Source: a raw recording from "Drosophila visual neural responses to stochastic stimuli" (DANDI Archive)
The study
The authors manipulate ion channel expression in single neuron types of the fly motion-detection circuit and ask how the timing of excitatory and inhibitory inputs sets the speed tuning of the direction-selective T4 (light-edge) and T5 (dark-edge) cells.

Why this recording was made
It is one of many. Going by its label, this female is a genetic control carrying the cac RNAi transgene with no target cell type. The optic lobe of the living fly was imaged by two-photon (930 nm); T4 and T5 express GCaMP6f, brighter when calcium rises. Left: fluorescence, fixed contrast. Right: dF/F against each pixel's 25th percentile in this clip, -57.6% (black) to +511.4% (white), dim pixels damped. Clip 0 to 59.69 s, 195 frames, each averaging 4 raw frames (stated 13 Hz, so about 0.31 s per frame; the header's 3 Hz is taken as an error); only the first 780 of 12762 raw frames. The session included sine-wave gratings, but what was shown when is not stored. Scale and orientation unknown. Stripes or uniform flicker are probably stray stimulus light; black margins and jumps can come from motion correction (28 raw frames were moved back). Bleaching uncorrected. Not chosen for its content; may be uneventful.

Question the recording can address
Does T4/T5 fluorescence change during this minute, and if so where and when?

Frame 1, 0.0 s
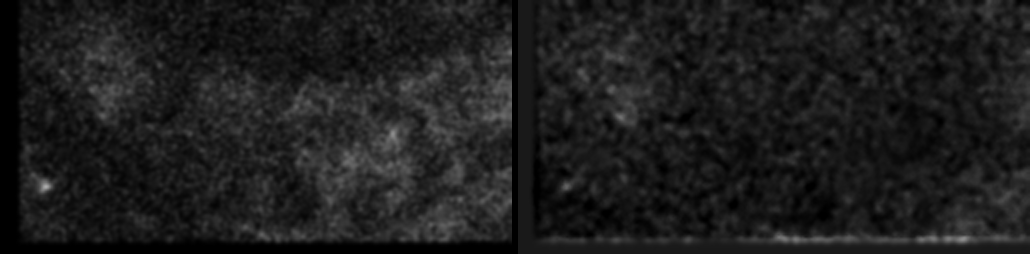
T4 and T5 are the first direction-selective neurons in the fly's motion pathway: T4 dendrites in the medulla read moving light edges, T5 dendrites in the lobula read dark edges, and both send axons to four lobula plate layers, each tuned to one direction. Known work attributes this selectivity to excitatory and inhibitory inputs reaching the dendrite from neighbouring points in space with different delays; the study asks how that timing sets preferred speed. The RNAi targets cacophony, the voltage-gated calcium channel that drives transmitter release, but with no target cell type here, release should be normal, making this fly a reference for knockdowns.

At the start the T4/T5 processes appear close to rest. GCaMP6f shows a dim, patchy band of neuropil, probably packed dendrites or axon terminals, beside a darker region with little labelling, plus a separate faint patch and one compact bright spot that could be a bouton or a soma. Relative to each pixel's own low level, calcium is near baseline almost everywhere, including the enlarged neuropil, which shows only grain. The separate patch is slightly raised, perhaps weak activity, though a single noisy frame cannot settle that; the bright rim is probably a motion-correction edge.

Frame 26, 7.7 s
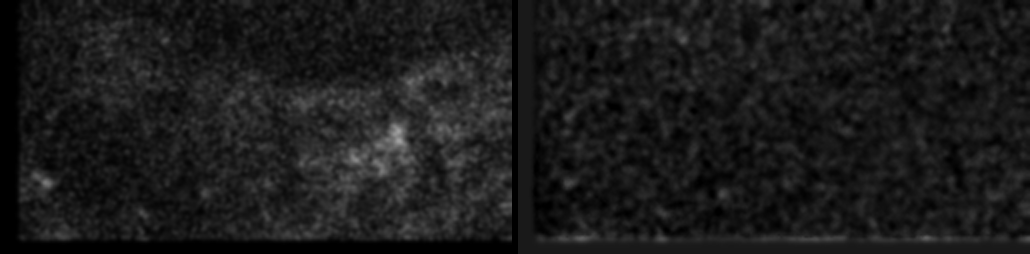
A subset of T4/T5 processes goes through a modest calcium rise that ends within a few seconds. By 1.2 s GCaMP6f has brightened in a spot and strand on the neuropil border and in tissue toward the far end, while much of the neighbouring neuropil changes little. A cluster of spots inside the neuropil follows, peaking at 1.5 to 2.2 s at about 50% dF/F. The border signal fades first; the cluster dims steadily from 2.5 s, has about halved by 3.7 s, and is back to grain by about 5 s.

Staggered, local signals fit different groups of cells being depolarised in turn, with calcium entering through voltage-gated channels, as expected if something crossed their receptive fields; whether a stimulus did so is unknown. GCaMP6f usually decays in under a second, so the cluster's slower decline probably reflects continued input. A large motion-correction shift at 0.6 s comes just before the cluster brightens, so refocusing could contribute, although the distant compact spot persists afterwards. The separate patch raised at the start has mostly faded by 0.3 s, consistent with a brief response already ending.

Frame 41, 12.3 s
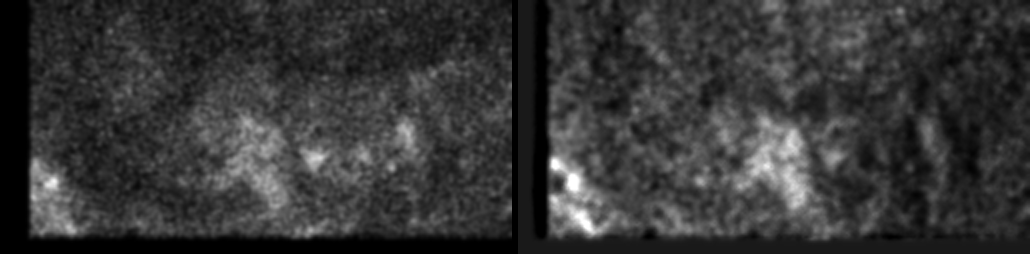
After several quiet seconds, T4/T5 processes become active again, and the activity soon starts to travel. Tissue outside the labelled neuropil also brightens, from about 8.6 s, roughly doubling by 12 s. That rise is fairly even and ignores the labelling pattern, so it is probably stray light from a brightening screen; it lifts dF/F everywhere, and only local rises above it should be read as calcium. A deep spot outside the main cluster brightens at 9.2 to 9.8 s, then a patch on the neuropil border from 10.2 s. The separate rounded patch lights up broadly at 11.4 to 11.7 s, neuropil nearer the cluster at 12.0 s as the rounded patch fades, and a patch beside the old cluster at 12.3 s.

The rounded patch's loss within about 0.3 s fits GCaMP6f decay after a short depolarisation. From the rounded patch onward, neighbouring groups light in order, as a moving edge crossing adjoining receptive fields would drive them. A brightening screen makes a light edge likely, and light edges drive mainly T4 (PMC7069908). The earlier deep and border spots lie outside that order and may be cells with other preferences.

The old cluster stays steady through 11.7 s, which argues against a large focal shift until then. At 12.3 s the compact spot has moved and paired light and dark edges appear in the cluster, so the tissue shifted sideways, but the broad patch has no dark partner, so calcium is likelier.

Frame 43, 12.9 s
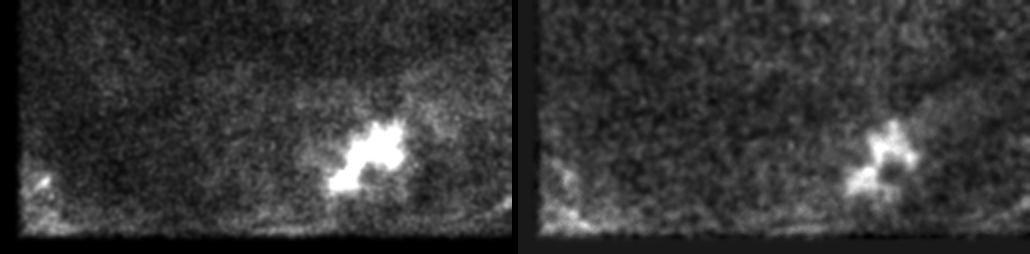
T4/T5 neuropil now gives its strongest calcium signal so far, and it is moving through neighbouring groups. The broad patch beside the old cluster has mostly faded by 12.6 s as foci at the cluster's near edge and within it brighten. By 12.9 s the signal fills the cluster itself as an intense, branching patch that saturates the fluorescence view and stands about 200% dF/F above the field, while the broad patch is near baseline.

Known work shows that neighbouring T4/T5 cells view neighbouring points in space, so this order is what a moving edge sweeping across their receptive fields would produce, although successive local stimuli would look similar. The unlabelled tissue remains bright, which still favours a light edge acting on T4.

Movement probably contributes. The cluster's resting spots are masked by the saturated patch, so their focus cannot be judged, and a faint border appears across the tissue. The compact spot moves only slightly, and the other way, so sideways movement alone cannot carry the signal this far, but a focal change could exaggerate the final brightening.

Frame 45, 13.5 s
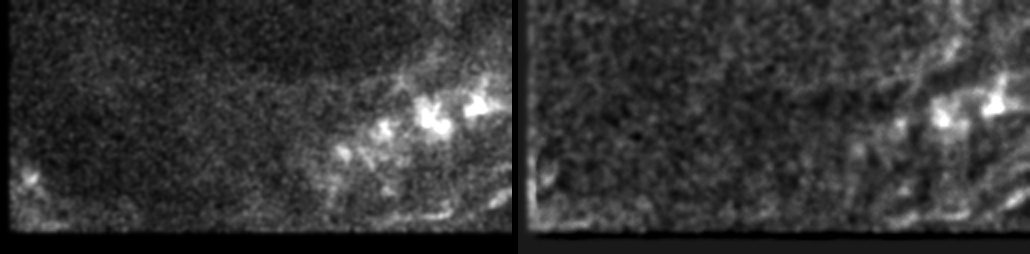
The calcium signal keeps travelling along the T4/T5 neuropil. The branching patch that was so intense at 12.9 s is still bright at 13.2 s, although its dF/F above the field has fallen by a third to a half, as the next group along peaks. By 13.5 s the first patch is down to about a fifth and the second group is starting to dim, while a third, farther along, brightens with thin processes attached.

Each group probably depolarises briefly, and its calcium falls once its input ends; losing roughly half in 0.3 s is compatible with GCaMP6f, whose signal decays at about 1 to 5 per second at room temperature (PMC5138832). A continuing order across several neighbours strengthens the case for an edge crossing adjoining receptive fields. Other control flies in this dataset show an ordered sweep at the same time in their recordings, so a shared, scheduled stimulus is far likelier than spontaneous activity. Nothing here shows direction selectivity, since no opposite sweep is available.

The compact spot shifts slightly against the signal's travel, so sideways movement cannot carry the activity along. Movement still matters at 13.5 s: fine strands and paired light and dark edges sharpen across the tissue, probably because the tissue shifted or refocused, so I would not count those strands as active.

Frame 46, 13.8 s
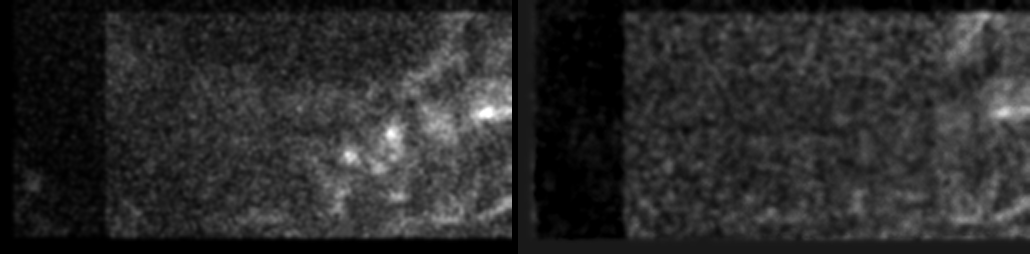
The T4/T5 activity is now confined mainly to the farthest group. The second group, bright at 13.5 s, has sunk to a diffuse glow near baseline in dF/F, while the third stays high as a narrower streak, so calcium has not clearly reached a further group. This fits brief depolarisation ending first in the cells that responded first, as a passing edge would produce, although the view stops just beyond the third group.

The near cluster's spots stand out again in fluorescence but barely in dF/F, so they are probably resting label returning to focus rather than renewed calcium entry.

The broad blank margin means motion correction made a large shift, probably after the brain moved abruptly. The compact spot is nearly lost because that margin covers it, not because its calcium fell. Since the cluster stays roughly in register, the second group's fading is probably partly real, but its speed is uncertain. My earlier small-shift arguments described only movement left after correction, so they cannot exclude larger tissue or focal motion.

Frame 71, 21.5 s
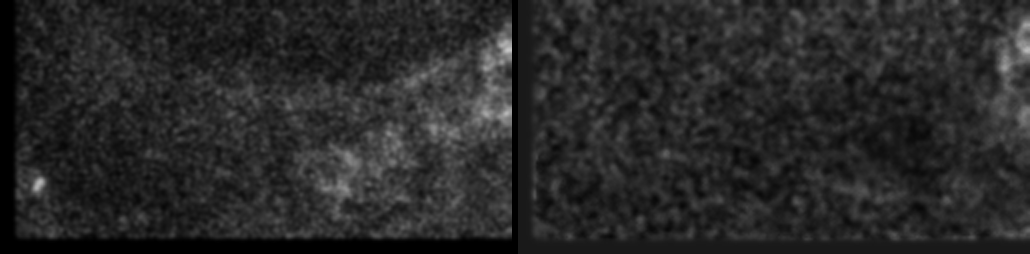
The T4/T5 wave reaches the far end of the visible neuropil and then gives way to smaller, local calcium rises. Far-end border tissue peaks at 14.2 to 14.5 s, as the third group fades, so the signal did pass beyond that group before the field edge cuts it off. The third group brightens again from 15.4 s, stays raised with fluctuations until about 18.5 s and is weak by 19.1 s, much longer than one GCaMP6f decay, so its input was probably sustained or repeated. After a quiet spell to 20.3 s, dF/F rises at the far end by 21.5 s, in foci on its border and just inside, while the near cluster stays at baseline. The unlabelled tissue, bright until about 20 s, has just begun to darken, so a dark edge may be entering the screen and driving T5; tissue shifting into view could contribute.

The separate rounded patch brightens at 17.8 s and is gone by 18.2 s, like its earlier brief responses, but a second large motion-correction shift accompanies it, so calcium is only one possible cause.

The compact spot is back by 14.2 s, confirming that it had been covered. The near cluster's distinct spots gradually blur into diffuse neuropil without a clear dF/F event, probably through slow focal drift or a return to resting calcium.

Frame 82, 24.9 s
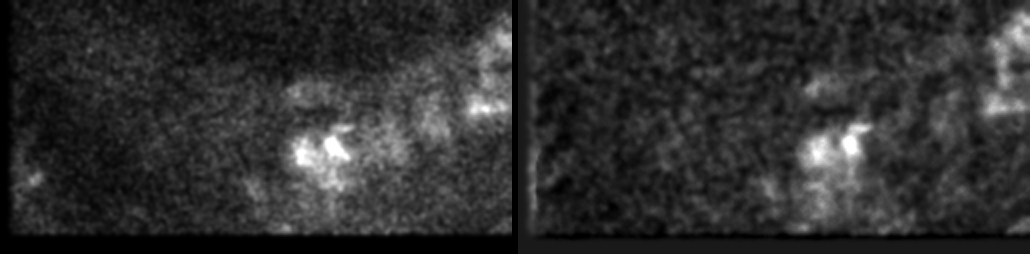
A calcium signal again passes between T4/T5 groups in order. The separate rounded patch lights first at 23.7 to 24.0 s, a diffuse patch between it and the near cluster at 24.3 s as the first fades, then two intense foci at the near cluster's near edge at 24.9 s, when the middle patch is back near baseline. This order resembles the bout of 11.4 to 12.9 s, about 12 s earlier, and runs the same way. The unlabelled tissue, however, is now darkening, where it brightened before. A dark edge moving in the same direction as the earlier light edge is therefore likely, which would drive mainly T5 rather than T4 (PMC7069908), though the stimulus itself is not recorded.

The far-end foci, raised since 21.5 s, persist to 24.9 s, so they precede this sequence and probably receive separate, sustained input.

A motion-correction margin borders the rounded patch at 23.7 s, so its extent is uncertain. The margin is gone by 24.0 s and the compact spot moves only slightly, so movement alone hardly explains the cluster's near-saturating dF/F.

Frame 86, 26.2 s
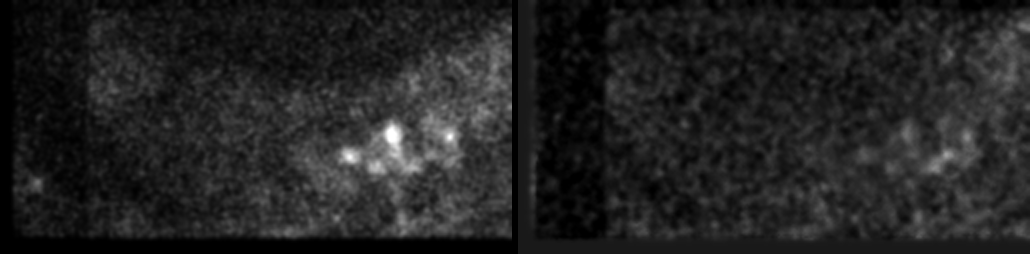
The T4/T5 calcium bout winds down, passing a weaker signal onward as it ends. By 25.2 s the near-side focus has faded to a diffuse glow while its neighbour is still raised and the next patch along rises moderately. By 25.5 s these have dropped well below their peaks, and at 25.8 s a short streak lights farther along, inside the neuropil. The order again fits an edge crossing adjoining receptive fields, but these last groups reach only about half their 12.9 to 13.5 s responses; weaker drive or a different focal plane could explain that. This bout uses much of the same strip as the first. In known anatomy T4 and T5 axons of one preferred direction share a lobula plate layer (PMC7069908), so a strip answering both a brightening and a darkening sweep is probably axon terminals there, although separate dendrites are not excluded.

The far-end foci, raised since 21.5 s, outlast the cluster's peak and fade between 25.5 and 26.5 s as the unlabelled tissue settles at its dark level, which fits an edge leaving the screen. Meanwhile compact spots sharpen in the near cluster with moderate, lingering dF/F, so resting label back in focus probably mixes with fading calcium. At 26.2 s a motion-correction margin dims the compact spot.

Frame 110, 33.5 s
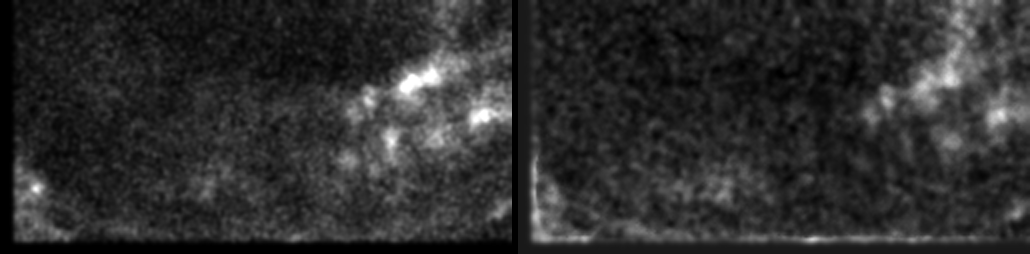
T4/T5 neuropil stays nearly quiet for about six seconds, then calcium rises at the far end and starts back along the border. The near cluster remains visible in fluorescence, but its dF/F sinks to grain by 32.3 s; the separate rounded patch rises briefly at 27.1 s and weakly at 31.1 s. Far-end border tissue lifts at 32.9 s, far-end foci and a process extending outward light by 33.2 s, and by 33.5 s strong dF/F fills a chain of patches farther back along the border.

The active processes are probably depolarised in turn, admitting calcium through voltage-gated channels, and this order runs away from the far end, opposite to the two earlier bouts. The unlabelled tissue has begun to brighten again, so a light edge is probably entering, this time from the side of visual space that the far end views. The far end also rose at 21.5 s, about 12 s earlier, when the unlabelled tissue was starting to darken, which supports a stimulus that alternates light and dark.

The compact spot and main cluster spots keep their positions, so sideways movement does not explain the new patches, although refocusing may add to the rise.

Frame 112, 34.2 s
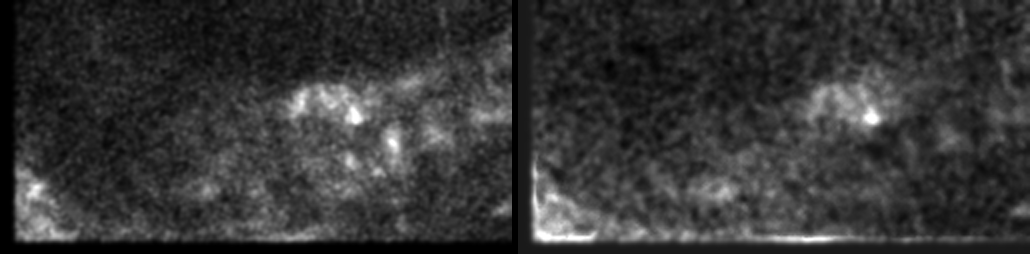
The calcium signal now runs along the neuropil border away from its far end. By 33.8 s the far-end focus and outward process have faded while two adjoining spots farther back along the chain surge into saturation. By 34.2 s the original border patches are near baseline in dF/F, one spot stays bright, and an arc of processes beyond it, only faintly raised before, has lit.

T4/T5 groups are probably depolarised briefly in turn as an edge crosses adjoining receptive fields, and the still brightening unlabelled tissue favours a light edge and T4. This travel opposes the earlier sweeps, which ended toward the far end, and it follows the border strip rather than the deeper strip those sweeps used. Known T4/T5 axons with opposite preferred directions end in different lobula plate layers (PMC7069908), so an edge moving the other way, answered by cells with the opposite preference, is the likeliest reading, although cell identity and stimulus are unknown.

The remaining bright spot and resting cluster spots hold position, so sideways movement cannot explain the travel, although refocusing may alter its strength.

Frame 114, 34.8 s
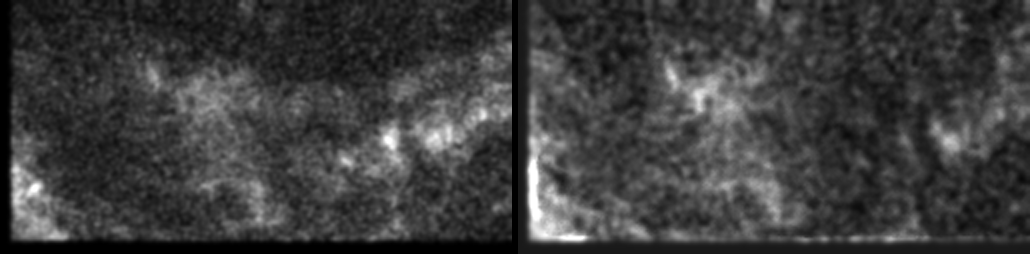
The T4/T5 calcium signal keeps travelling along the neuropil border, away from the far end. At 34.5 s the arc's bright spot has faded and a new patch has lit just beyond it. By 34.8 s the arc is near baseline in dF/F, while a branching patch and a thin outer process have risen farther along. A diffuse rise also fills the neuropil inward from this patch to an arched process; unlabelled tissue peaks at this moment too, so part of it is probably stray light from a bright screen, but the arched process stands above that and suggests that cells or branches at several depths share one region of visual space. Continued travel strengthens the case for a light edge crossing adjoining receptive fields.

Behind this front, a patch on the near cluster's far side has also brightened by 34.8 s. Two sites active at once could mean a second edge, as a grating would provide, or separate input. The compact spot and the main cluster spot hold position, so sideways movement explains neither rise, although refocusing may add to both.

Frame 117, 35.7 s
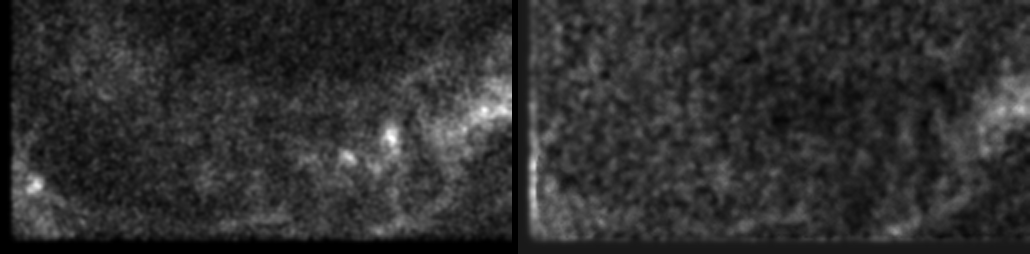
The border signal runs out while a second T4/T5 calcium signal continues in the opposite direction through the near cluster's neuropil. At 35.1 s dF/F has moved on from the branching patch to a ring of foci and a strand farther from the far end. This group fades by 35.4 s and is at baseline by 35.7 s, fitting brief depolarisation whose input has ended.

Meanwhile, activity starting on the cluster's far side spreads at 35.1 s into an adjoining strip toward the far end, and by 35.7 s that strip remains bright while the starting patch is only a glow. This strip belongs to the deeper neuropil that carried the sweeps toward the far end at 13.2 to 14.5 s and 25.2 to 25.8 s, so cells with that preference may be weakly driven again. Opposed travel need not mean two stimuli: the second optic chiasm inverts the anteroposterior axis between medulla and lobula (PMC6797552), so one edge could produce both if these were different neuropils, which is unproven here. That weakens my suggestion of a second edge.

The cluster's resting spots hold position with little dF/F, arguing against sideways drift, though fine processes appearing lower down suggest some refocusing.

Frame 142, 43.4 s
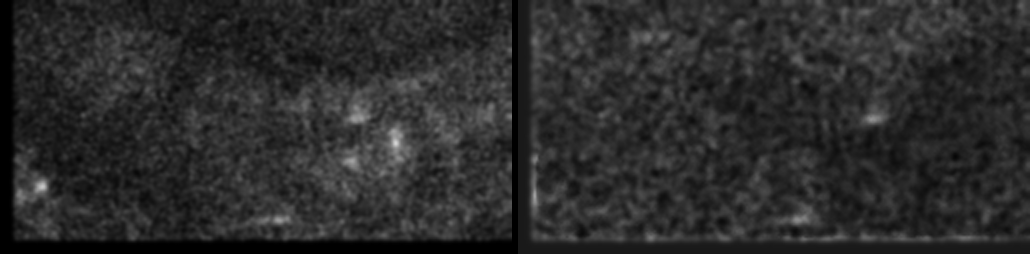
The T4/T5 neuropil settles toward rest over these eight seconds. The strip beyond the near cluster is still bright at 36.9 s, weakens by 38.2 s, partly recovers at 39.4 to 40.6 s and is lost by 40.9 s, much longer than GCaMP6f decay after one brief depolarisation. Sustained or repeated input could explain this, but thin curved processes along the neuropil border sharpen at 36.9 to 38.2 s and fade over nearly the same period. Refocusing onto resting label therefore probably contributes, and the strip's brightness at 35.7 s is weaker evidence for a travelling signal than I suggested.

From about 40.6 s a small spot on the cluster's inner side gains modest dF/F and is still raised at 43.4 s, when a short border streak also stands out. These may be local calcium rises or label drifting into focus.

The unlabelled tissue stays evenly bright throughout, so the screen was probably lit and unchanging. Quiet T4/T5 neuropil under steady light fits cells that need a moving edge, as in other work, where they hardly respond to full-field flashes (PMC13211874). The even light also lifts dF/F slightly everywhere, without calcium.

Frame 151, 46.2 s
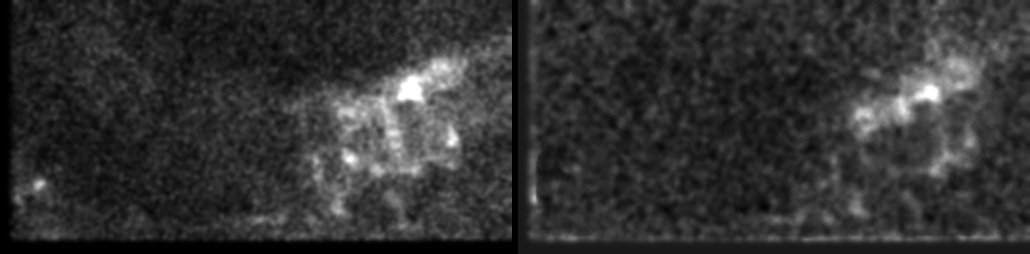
A strong calcium bout returns to the T4/T5 neuropil, entering from the far end where the field cuts it off. dF/F rises briefly in one far-end focus at 44.9 s and at the border beside the field edge at 45.5 s. By 45.8 s a chain of border patches farther back and a fainter loop of processes inside it have lit, and by 46.2 s the edge site is near baseline while the chain is at its brightest. Successive groups are probably depolarised as an edge crosses adjoining receptive fields, moving away from the far end as after 33.2 s and along the same border strip.

The far end has now risen at about 21.5, 33.2 and 45.5 s, about 12 s apart, although the sites and strengths differ, so a scheduled stimulus is likely. The unlabelled tissue is just starting to dim, so this edge may be dark, where the last was probably light.

The compact spot and near-side cluster spot shift only slightly, so sideways movement cannot explain the chain. Some cluster strands sharpen with little dF/F, suggesting refocusing adds resting label. The inner-side spot is lost by 44.9 s. The separate rounded patch and neuropil beside it rise briefly at 43.7 to 44.0 s, before the bout, with a border spot.

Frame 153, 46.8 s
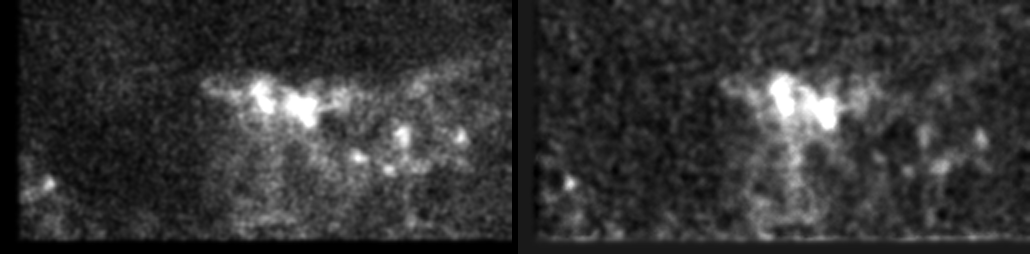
The calcium wave sweeps on along the T4/T5 neuropil border and intensifies as it leaves the far end. By 46.5 s GCaMP6f has dimmed in the brightest patch of the chain while two groups farther along light. By 46.8 s the earlier border is near baseline in dF/F and the next two groups saturate, with a thin process reaching beyond them. Each group is probably depolarised as an edge reaches its receptive fields, and its calcium falls once that input ends.

Weaker calcium also fills a column running inward from the bright patches to looped processes, as at 34.8 s. This again suggests branches at several depths sharing one region of visual space. The match almost exactly 12 s later is the best support yet for a recurring stimulus.

The compact spot and resting cluster spots drift together against the wave, so sideways movement cannot carry it. That drift probably explains the compact spot's paired bright and dark dF/F, while refocusing may sharpen the cluster spots.

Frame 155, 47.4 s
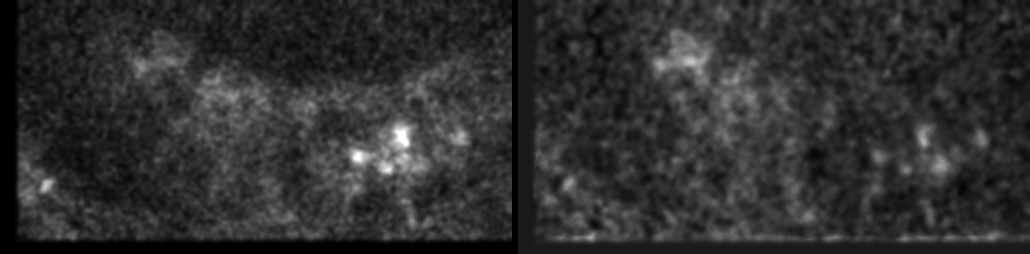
The calcium wave passes on to the T4/T5 groups farthest from the far end and weakens as it goes. By 47.1 s the two saturating groups have largely dimmed, while a beaded group just beyond them peaks, where only a thin process glowed before. By 47.4 s that group is a diffuse glow, and a looped patch still farther along shows modest dF/F. Each group is probably depolarised briefly as an edge crosses its receptive fields; the weaker ending could mean less drive or processes partly out of focus. The inner column's calcium also fades, apart from a short deep strand at 47.1 s, so its branches probably share the border groups' brief drive.

The looped patch recalls the ring at 35.1 s, extending the roughly 12 s match to the wave's end. The near cluster shows only modest, steady dF/F, without the opposed signal seen then, so my suggestion that one edge produced both now has less support. Its spots hold position, which excludes sideways movement as the wave's cause.

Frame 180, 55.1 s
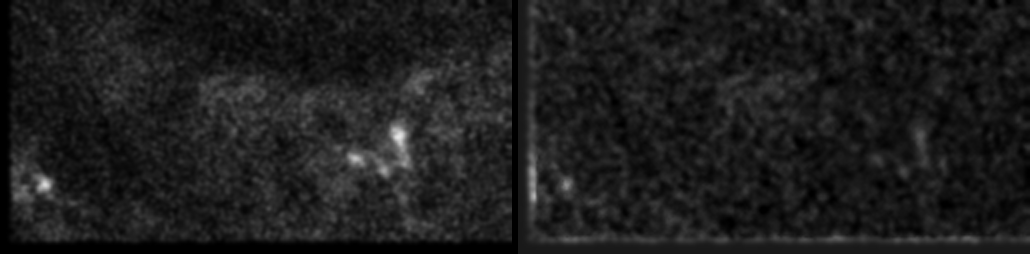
The travelling wave dies out in the T4/T5 groups farthest from the far end, and a slower, broader calcium rise follows around the near cluster. At 47.7 s a last bright patch lights where this end of the neuropil leaves the field, so the wave probably runs on out of view; only one faint focus remains near the looped patch's site at 48.6 s, near baseline by 49.8 s. Meanwhile the unlabelled tissue darkens from about 47.4 to 51 s. A dark edge is therefore the likelier cause of this wave, and T5 the likelier responder, along the same border strip that answered the brightening sweep at 33.2 to 35.4 s.

By 49.8 s GCaMP6f has brightened through much of the cluster's neuropil and the border toward the far end, with the strongest dF/F in a streak beside the main spot. This rise weakens by 51.1 s and is mostly gone at 52.6 s, outlasting GCaMP6f decay after one brief depolarisation, so input was probably sustained or repeated. The separate rounded patch rises briefly at 51.7 s, then a border patch more weakly at 52.0 s.

The main spots hold position, and the motion-correction margin persists after the rise fades, so sideways movement alone cannot explain the broad rise; sharper border strands still suggest refocusing. Near the compact spot, a thin curved process stands out at 48.6 to 49.2 s, through calcium or focus.

